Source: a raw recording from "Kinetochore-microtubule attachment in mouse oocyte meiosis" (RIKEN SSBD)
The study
The authors ask how the stability of kinetochore-microtubule attachments is controlled in meiosis I, looking at the kinase Aurora B/C, the phosphatase PP2A-B56 and the stretching of bivalents (paired homologous chromosomes).

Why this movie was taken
It is one of a set of oocytes expressing 3mEGFP-PP2A-B56ε (green), with or without monastrol, a kinesin-5 inhibitor generally used to prevent bipolar spindle formation. The file name includes "monastrol", but the set mixes both conditions and this oocyte's treatment is not recorded. Magenta is not named; it marks chromosomes or kinetochores. Left: confocal fluorescence, maximum projection of 25 planes 1 µm apart, so depth is lost. Right: transmitted light, middle plane only, so the panels need not show the same structures. 0.068 µm per pixel, 30 µm field. 45 frames, about 15.1 min apart, 0 to 662.7 min; the stage at time 0 is not recorded. Ten frames are missing and black. Whole-field jumps are probably microscope re-centring. Smoothed, gamma 0.8, fixed contrast per channel for this movie alone; a weak channel may show mostly background. Bleaching is uncorrected. Nobody chose this recording for what it shows.

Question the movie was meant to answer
Where is PP2A-B56ε relative to the magenta structures, does its level there change over time, and does any change depend on bivalent stretching?

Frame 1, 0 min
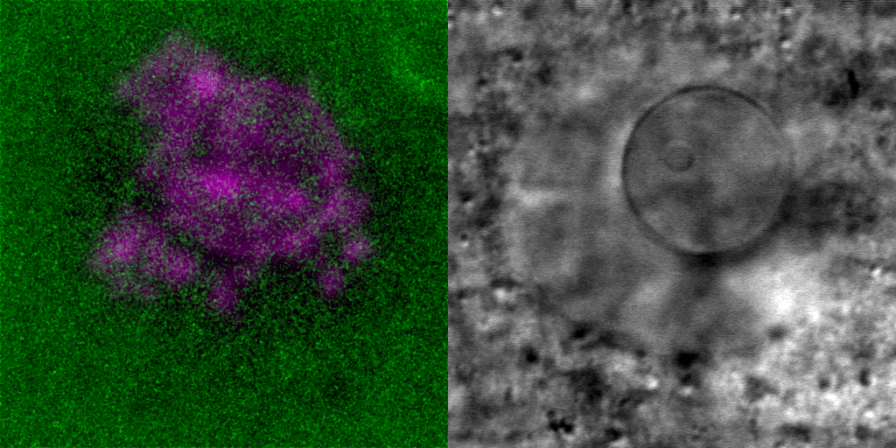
This mouse oocyte still appears to be in prophase I, before its nucleus breaks down. A smooth, granule-free zone in transmitted light is probably the germinal vesicle, the large oocyte nucleus. The sharp sphere inside it, about 11 µm across, is best read as the nucleolus, with a small vacuole-like inclusion. The magenta marker forms a shell of similar size with brighter clumps and outlying patches, as expected for chromatin wrapped around the nucleolus with dense heterochromatin. That favours a chromosome label, and no separate bivalents are resolved.

PP2A-B56ε is diffuse in the cytoplasm and weaker around the chromatin, suggesting that the nucleus largely excludes it. It forms no kinetochore-like spots.

In mouse oocytes generally, nuclear breakdown releases 20 condensing bivalents, and a spindle assembles around them without centrioles. Aurora B/C phosphorylates kinetochore proteins and destabilises microtubule attachments; PP2A-B56, recruited largely through BubR1, opposes it. Spindle forces stretch bivalents, which may move kinetochores away from Aurora B/C. Monastrol should prevent bipolar stretching, so the experiment can ask whether PP2A-B56ε accumulates without it. This oocyte's treatment is unknown, and neither kinetochores nor stretching can be assessed yet.

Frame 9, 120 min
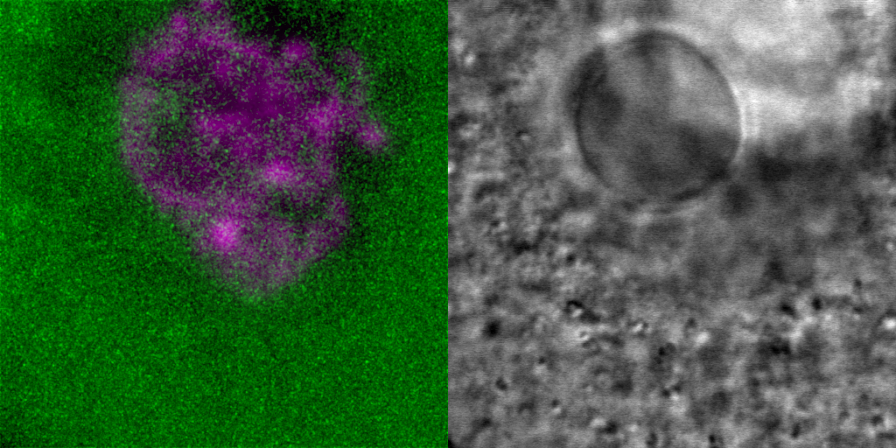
The oocyte still appears to be in prophase I two hours into the recording: its nucleolus keeps a sharp edge and a diameter of about 11 µm. In mouse oocytes generally, the nucleolus disperses around nuclear breakdown as CDK1 activity rises. Its persistence suggests that CDK1 is still restrained, probably by cAMP-PKA signalling, though the culture conditions are not recorded.

The chromatin stays clumped around the nucleolus without resolving into bivalents, but its outlying patches lie differently, with a broad lobe now extending beyond one side. The nucleus has probably turned or shifted, perhaps stirred by cytoplasmic actin and motors; this is not clear condensation. The nucleolar inclusion looked larger from 30 to 60 min and is absent now, which rotation out of the single transmitted-light plane could explain.

PP2A-B56ε remains mostly diffuse in the cytoplasm, where its signal is about a quarter brighter than at 60 min; continuing synthesis of the fusion protein or a change of focus could explain this. A weak, broad patch overlaps one edge of the chromatin, but the nucleus is still largely dark and there is no kinetochore-like enrichment, so the response to bivalent stretching cannot yet be tested.

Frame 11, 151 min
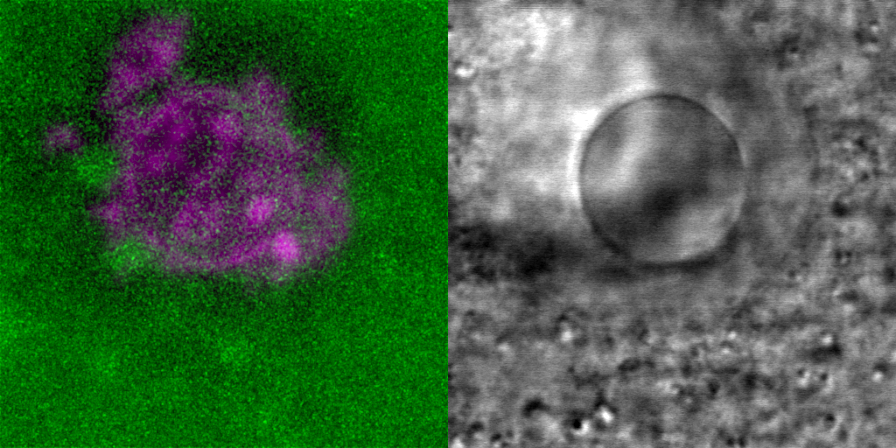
The oocyte still appears to be in prophase I. Its nucleolus keeps a sharp edge and a diameter of about 11 µm, and a faint arc in transmitted light between smooth nucleoplasm and granular cytoplasm is probably the nuclear envelope. The chromatin seems to keep turning: its two brightest clumps, likely heterochromatin, swing around each other through the interval, and their projected separation falls from roughly 5 to 3 µm. Rotation in depth could explain that, as could local compaction. A lobe and a small outlying patch now stand apart from the perinucleolar mass, but no separate bivalents are resolved.

PP2A-B56ε now stands out in two blurred patches, 2-3 µm wide, beside the chromatin, with fainter ones in the cytoplasm. They strengthen a pattern already hinted at: a patch about half as strong lay at the chromatin edge at 120 and 136 min. They avoid the brightest chromatin and are too broad for kinetochore recruitment. They may be perinuclear assemblies, possibly microtubule-organizing centres, or cytoplasmic pockets overlapping in projection; position alone cannot choose between them. The weaker signal around much of the chromatin still argues against nuclear breakdown.

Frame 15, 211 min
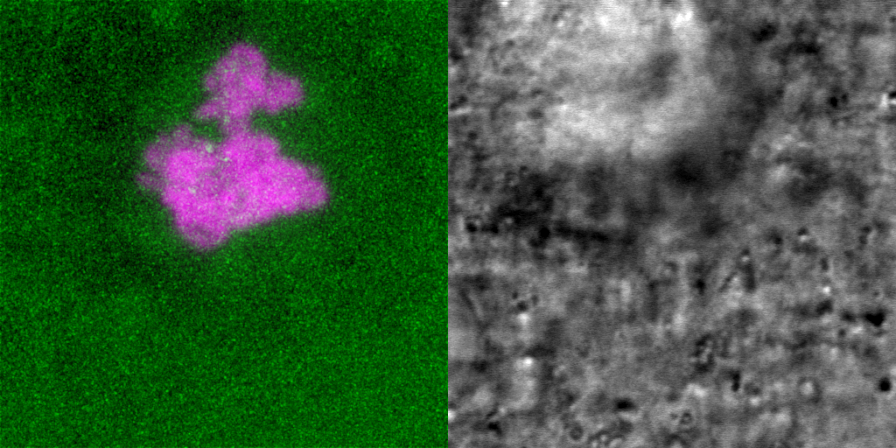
The oocyte has broken down its nucleus and entered meiosis I. At 196 min the nucleolus was still round but its edge was fading; by 211 min it is gone, and granular cytoplasm has moved into much of the clear zone. This late, rapid change suggests CDK1 crossed its activation threshold, disassembling nucleolus and envelope together. The chromatin had already become more thread-like and lobed by 196 min, then collapsed from about 17 to 13 µm across as its signal brightened, consistent with condensation and clustering of bivalents, though none is resolved.

PP2A-B56ε has lost its dark nuclear exclusion zone and now reaches the chromatin, with lower cytoplasmic signal, perhaps through dilution into nuclear volume or bleaching. Its perinuclear patches recurred at 181 and 196 min, so they were not a single-frame accident, but are gone now; microtubule-organizing centres dispersing or cytoplasmic pockets vanishing with the envelope would both fit. A few faint specks over the chromatin could be early kinetochore recruitment or noise.

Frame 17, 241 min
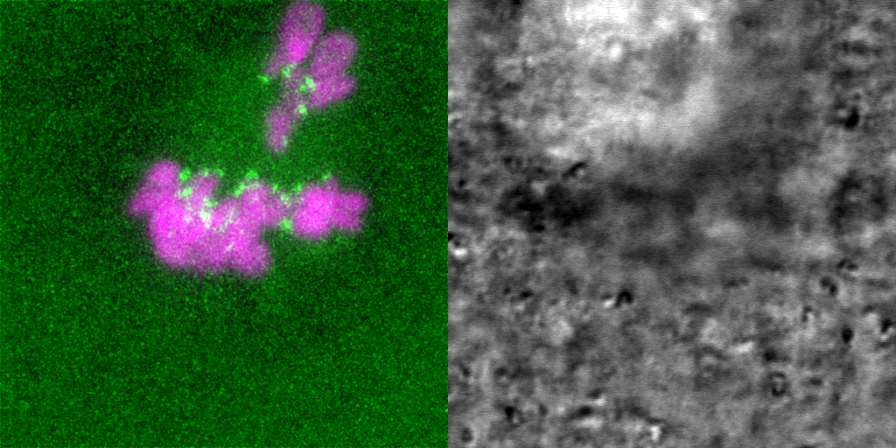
PP2A-B56ε is now being recruited to the chromosomes, probably at kinetochores. Discrete foci, about 0.5-1 µm across, appear by 226 min and become brighter and more numerous by 241 min, so at least some of the faint specks at 211 min were probably early recruitment. BubR1 docking is a likely cause.

The bivalents are individualising: the chromatin mass has opened into a broad cluster and a smaller group of rod-like bodies, now about 2 µm apart, which strengthens the chromosome reading of the magenta marker. Many foci line the chromosome edges facing the space between the groups, while most arms point outward. Microtubules growing from that space probably orient kinetochores inward and push arms outward. PP2A-B56ε is also slightly raised there, perhaps in a forming spindle.

An early ball-shaped spindle and a monopolar one both fit. Sister-kinetochore pairs cannot be assigned to bivalents, but no clear stretching is visible, so initial recruitment may not require it.

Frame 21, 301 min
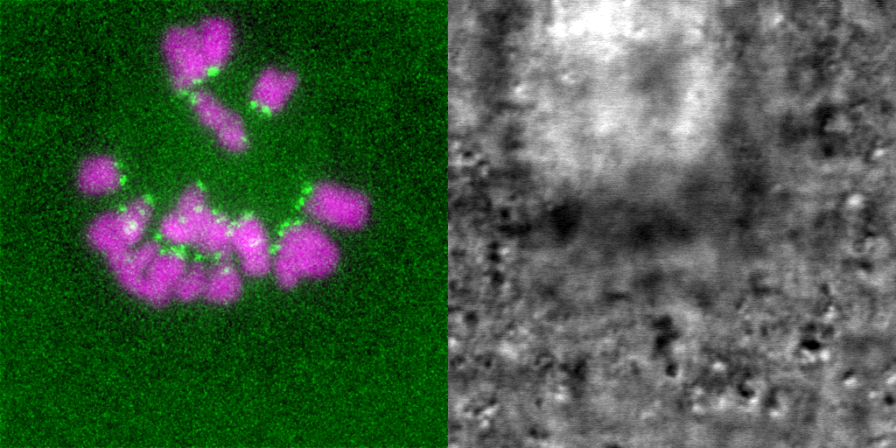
The bivalents keep individualising and spread around a widening chromosome-poor centre. By 256 min a squarish bivalent has separated from its group, and by 301 min the lower chromosomes form an arc broadening from about 16 to 20 µm, with another row of foci exposed in a gap inside it. PP2A-B56ε remains in discrete foci, mostly on inward-facing edges while arms point outward. Kinetochore attachment and microtubule pushing on arms probably produce this arrangement, around either an early ball-shaped spindle or a monopole.

The squarish bivalent carries two foci on its inward side throughout, suggesting that its kinetochores are not pulled apart, although pairing is uncertain. An elongated body stays about 5 µm long from 256 min with faint foci near both ends; it may be a stretched bivalent or simply a long rod-shaped one.

PP2A-B56ε is probably still loading: its brightest foci gain roughly half in contrast between 241 and 301 min, while the diffuse cytoplasmic signal falls slightly. This rise comes while most bivalents show no evident stretch, which argues for recruitment set by cell-cycle time or BubR1 docking rather than tension, though foci clear of overlapping chromatin also become easier to see.

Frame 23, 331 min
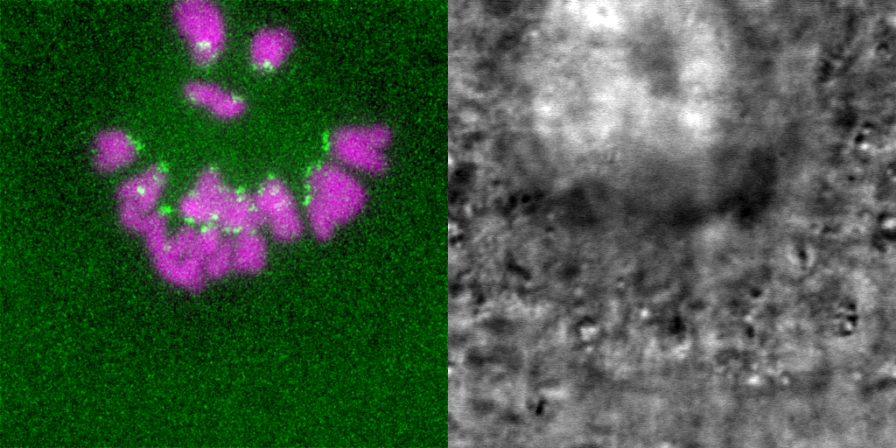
The bivalents stay arranged around a central assembly that is still enlarging in one direction. The squarish bivalent has moved about 1 µm farther from the main arc, and the chromosome set has lengthened by roughly 2 µm along that axis, while the arc stays about 20 µm wide. In transmitted light a rounded, granule-poor zone fills the space between the groups, bordered by a darker band near the arc; microtubules probably exclude organelles there. Two hours after nuclear breakdown no plate or pair of poles is evident, so an early ball-shaped spindle and a monopole both still fit.

PP2A-B56ε remains in foci facing this centre, with no clear change in brightness. The squarish bivalent's two foci stay within about 1.5 µm of each other. The rod has separated from its neighbour and turned, but its end foci are no farther apart, and one now lies on its side; this weakens the stretched-bivalent reading, though tilt could contribute. PP2A-B56ε therefore persists without evident increasing stretch.

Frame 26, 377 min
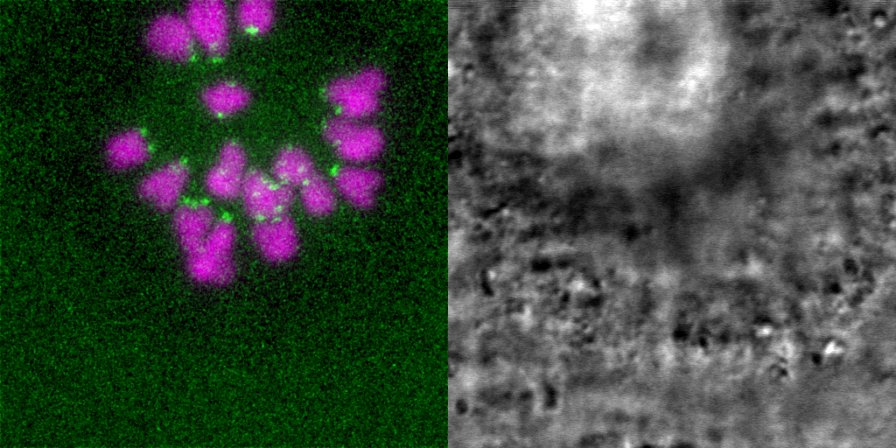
The bivalents have largely finished individualising: the crowded lower arc breaks into compact bodies, each about 2-4 µm long, while the whole set stays about 19-20 µm wide. Continued condensation and microtubules pushing on arms probably separate them. The lump at one end of the arc has resolved into three bivalents, which keep PP2A-B56ε foci on their inward faces; the uppermost carries two about 1.5 µm apart on the same side. If these are homologous kinetochores, both face one centre, as a monopole would produce. Still, an early bivalent belt around a bipolar spindle seen end-on would look similar and hide stretching in depth.

The rod shortens from nearly 5 to 3 µm, so its earlier length is poor evidence of stretch, and tilt probably contributes. Its small foci now lie on opposite long sides, about 2 µm apart.

PP2A-B56ε foci persist while its diffuse signal looks dimmer, perhaps from bleaching. Retention still shows no evident need for stretching.

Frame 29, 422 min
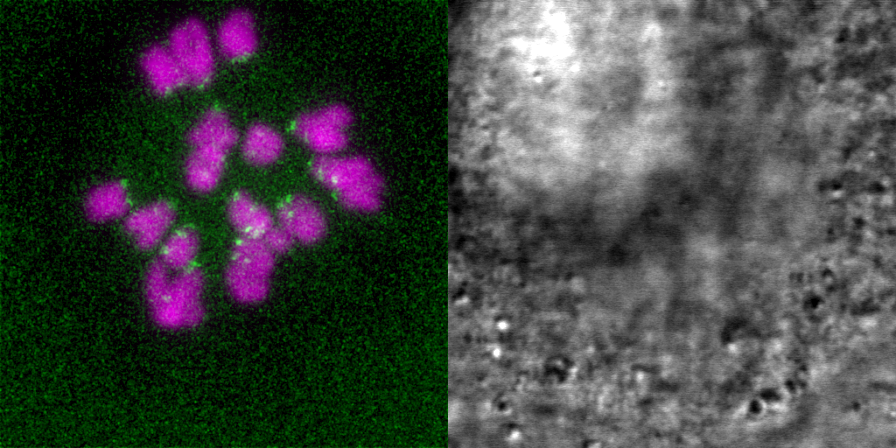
The oocyte is still rearranging its bivalents about 3.5 hours after nuclear breakdown, without forming a plate. The set's long axis stays near 16 µm while two bivalents from the inner edge of the lower arc move about 1-3 µm into the centre relative to their neighbours. One meets the former rod end to end; the other now looks round. Microtubules may pull them inward, or they may slide over a three-dimensional shell around the spindle and only project onto its centre. A monopole therefore remains possible, as does a bipolar spindle tilted in depth.

The former rod lengthens along the line joining its two opposite PP2A-B56ε foci, which separate from about 2.0 to 2.6 µm by 392 min. This could be slight stretching or rotation; by 422 min overlap hides the lower focus.

PP2A-B56ε persists in foci on most other bivalents, mainly facing inward. They dim by about 15% while the diffuse cytoplasmic signal falls by about 40%. The kinetochore pool is therefore kept better than the free pool, and bleaching is a likelier cause of the dimming than selective release. No link to stretching is established.

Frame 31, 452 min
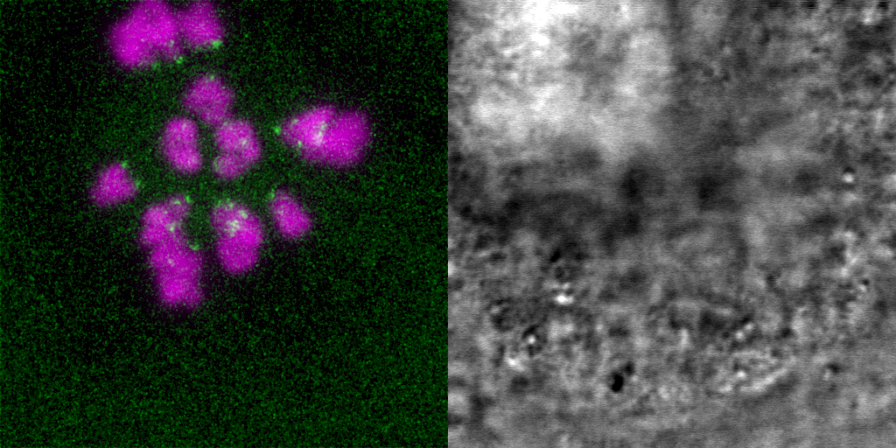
The oocyte still has no metaphase plate about four hours after nuclear breakdown, and its bivalents keep shuffling individually. The former rod and the body beneath it separate, so their end-to-end contact was transient or only overlap in projection. The round bivalent moves about 1.5 µm toward them relative to the surrounding set and now looks notched, perhaps because it has turned. Microtubule pulling and pushing, or sliding over a three-dimensional shell, could both do this.

PP2A-B56ε persists on outer bivalents, mostly facing the centre from all sides. Two bivalents overlap at one flank, with foci at the inward tip and along their seam, as expected if each faces inward. This arrangement, this late, leans toward a monopole, but a bipolar spindle viewed end-on remains possible.

The three central bivalents carry only weak foci. Depth or real loss could explain this. The former rod keeps its outer focus, but its opposite one is not clearly resolved, so stretching cannot be measured.

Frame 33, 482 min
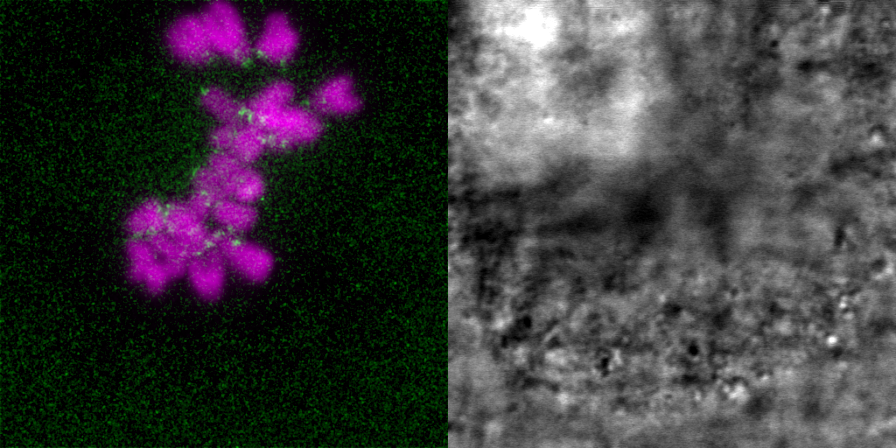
The oocyte abruptly reorganises its bivalents from a ring around an open centre into a crooked band. At 467 min the central bivalents have begun approaching the lower and right-hand groups; by 482 min the isolated flank bivalent has joined the lower cluster, and the band's middle is only about 5 µm wide. One group remains separate across a 2-3 µm gap. Microtubules may be congressing bivalents toward a spindle equator, or the whole assembly may have turned, showing a three-dimensional shell from another side.

The lost common centre weakens my earlier lean toward a simple monopole. Yet this is not a clear plate: many PP2A-B56ε foci lie in seams within clusters, with arms pointing outward, rather than along both sides of the band. A collapsed or multipolar spindle remains possible.

PP2A-B56ε persists at these foci. One slender bivalent beside the gap has foci near both ends, about 3 µm apart, possibly indicating stretch, but some may belong to its neighbour. No stretch-dependent change can be inferred.

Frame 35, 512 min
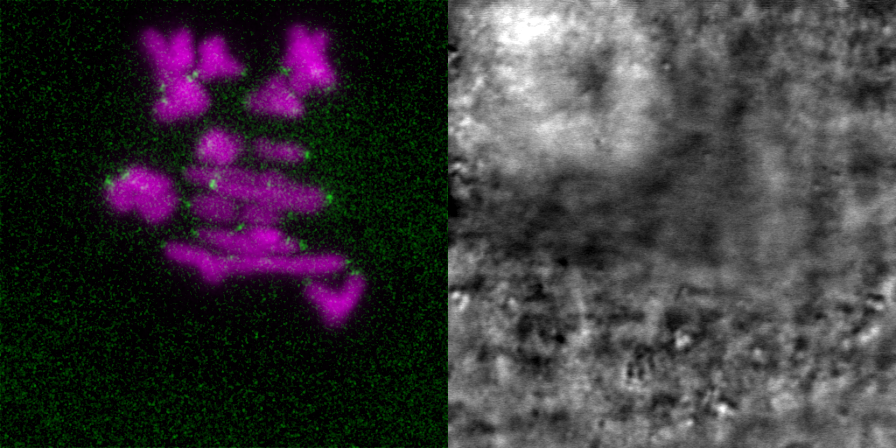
The oocyte now shows many bivalents drawn out along a shared axis, the strongest evidence so far for bipolar spindle forces. Within 30 min the crooked band's compact bivalents gave way to a stack of roughly parallel, elongated bodies, with PP2A-B56ε foci at several opposite ends. Opposing microtubules probably pull homologous kinetochores apart while chiasmata hold the arms. The stretch may be new, or a turning spindle may have brought into view bivalents already stretched in depth, which a projection would show as compact. Two stretched bodies carry end foci about 7-8 µm apart. The lowest rod, about 12 µm long, may be several bivalents overlapping, and homologues beginning to separate cannot be excluded.

This argues against a persistent monopole, although treatment remains unknown and earlier monopolarity is possible. Alignment is incomplete: several compact bivalents lie outside the stack, and one beside it has two foci about 1.2 µm apart on its outer face, suggesting that both kinetochores face one pole.

PP2A-B56ε is therefore present on both stretched and compact bivalents. Some stretched tips are bright, but others are faint, so no consistent rise with stretch is evident.

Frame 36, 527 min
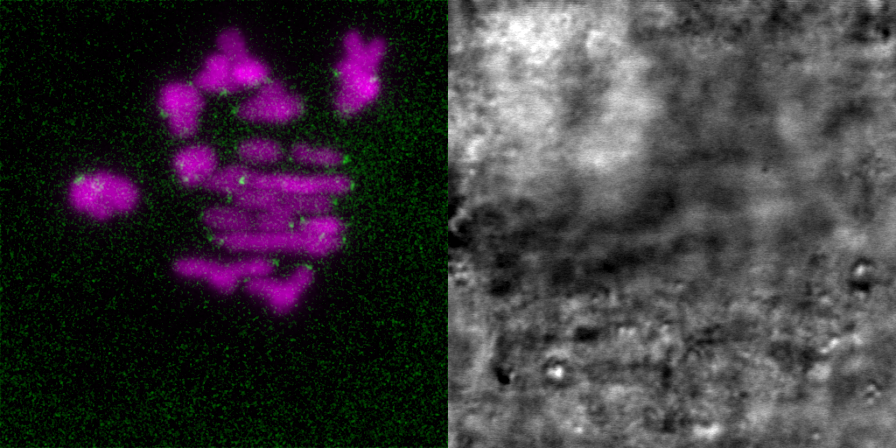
The bipolar forces are holding: the oocyte keeps its stretched bivalents parallel, and one well-marked bivalent has end foci of PP2A-B56ε still 7-8 µm apart. Steady stretch suggests that opposing microtubule pull is balanced by chiasmata, without general homologue separation. One aligned pair of bodies, split by a gap under 1 µm, could be a bivalent thinned in the middle or separated homologues. The 12 µm rod noted at 512 min was probably overlap: its region now shows separate bodies.

The outlying body moves about 4 µm farther from the stack along the stretch axis, and its two PP2A-B56ε foci still lie on the outward side. It is about 5 µm long, against 2.5-3 µm for other compact bivalents, so it may be two bivalents overlapping. If the two foci belong to one bivalent, both its kinetochores lead and one pole is probably pulling it, as in a syntelic attachment. Other compact bivalents also remain unaligned.

PP2A-B56ε thus stays on bivalents under sustained stretch and on the outlying, probably mono-oriented chromatin, with no clear brightening; opposite ends of stretched bodies still differ, so stretch dependence remains unresolved.

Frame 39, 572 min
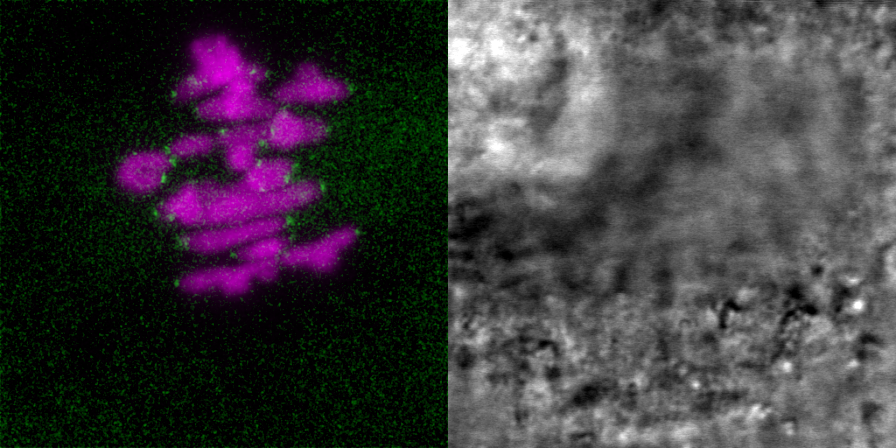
The oocyte is gathering its bivalents into one ragged equatorial band about six hours after nuclear breakdown. At 542 min the upper group was still separate from the stretched stack and two compact bodies lay off to one side where a single outlier had been at 527 min; by 572 min the groups are bridged and only one round body remains there, now next to the band. The outlier's PP2A-B56ε foci faced outward at 527 min, but by 542 min both bodies carried foci on their inward sides, and the remaining round body still does. If these are the same chromosomes, they turned within about 15 min and were then drawn toward the band, as attachment correction would produce; identity across these intervals is uncertain.

Bipolar tension persists: one parallel bivalent still has end foci about 7 µm apart, and the shared axis has tilted slightly, probably with the spindle. Diffuse PP2A-B56ε is higher in a smooth, organelle-poor area on one side, probably part of the spindle. No general homologue separation is evident.

Foci on the round body look as bright as many on stretched bivalents, so high PP2A-B56ε does not clearly require stretch.

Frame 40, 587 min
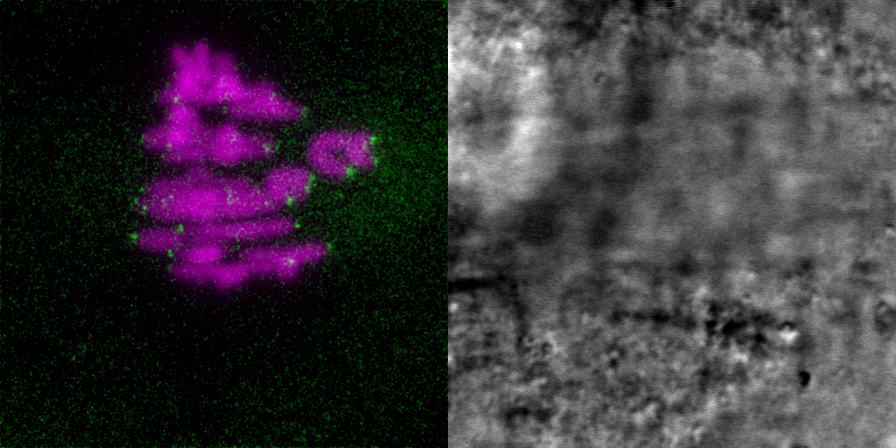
The oocyte still has bivalents under one-sided pull while the rest of its plate straightens. The round bivalent is gone from one flank, and a ring-shaped body, perhaps two bivalents overlapping, now sits beyond the opposite flank with PP2A-B56ε foci mostly on its far, outward side. Probably the round bivalent, whose foci already faced the band at 572 min, has joined the band, while compact bivalents that already lay at the opposite edge were drawn out by about 5 µm. The round bivalent could instead have been pulled right across, but that would need about 14-15 µm in 15 min, and identity cannot be traced between frames. A compact bivalent near the ring also carries its foci outward, probably mono-oriented toward the same pole.

The other bivalents lie more nearly parallel, with ends better aligned on one side, so bipolar tension persists without general homologue separation.

PP2A-B56ε looks at least as bright on these compact bivalents as on most stretched tips. This again argues against stretch being required for high recruitment, and low tension may even favour BubR1-dependent docking, though depth limits comparison.

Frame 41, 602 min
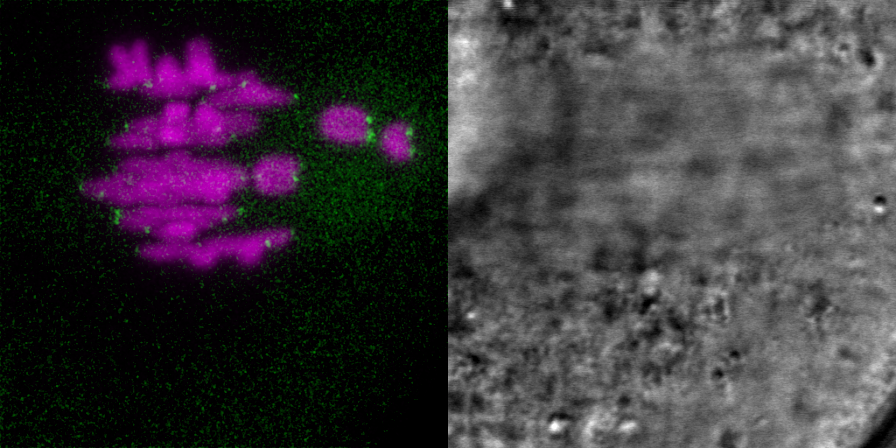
The oocyte keeps most bivalents under bipolar tension while at least two bodies are drawn farther toward one pole. The ring at 587 min now resolves into a round body about 3.5 µm across and a smaller one; relative to the plate they have moved outward by roughly 2-3 and 4 µm. Each carries PP2A-B56ε foci on its outward face, as expected if one pole pulls both. They are probably mono-oriented bivalents that had overlapped, though the small one could be a univalent. The compact bivalent near the plate barely moves and also has outward foci.

The plate's bodies remain parallel. The gap in one lower row has closed and its end foci lie about 8 µm apart, down from 11, so offset bivalents sliding into register fit better than homologues separating.

PP2A-B56ε is bright on the round body but also in one stretched-end cluster, and fainter on other tips and the compact bivalent. Recruitment therefore does not track stretch simply. Its diffuse signal stays raised poleward of the plate, probably in the spindle.

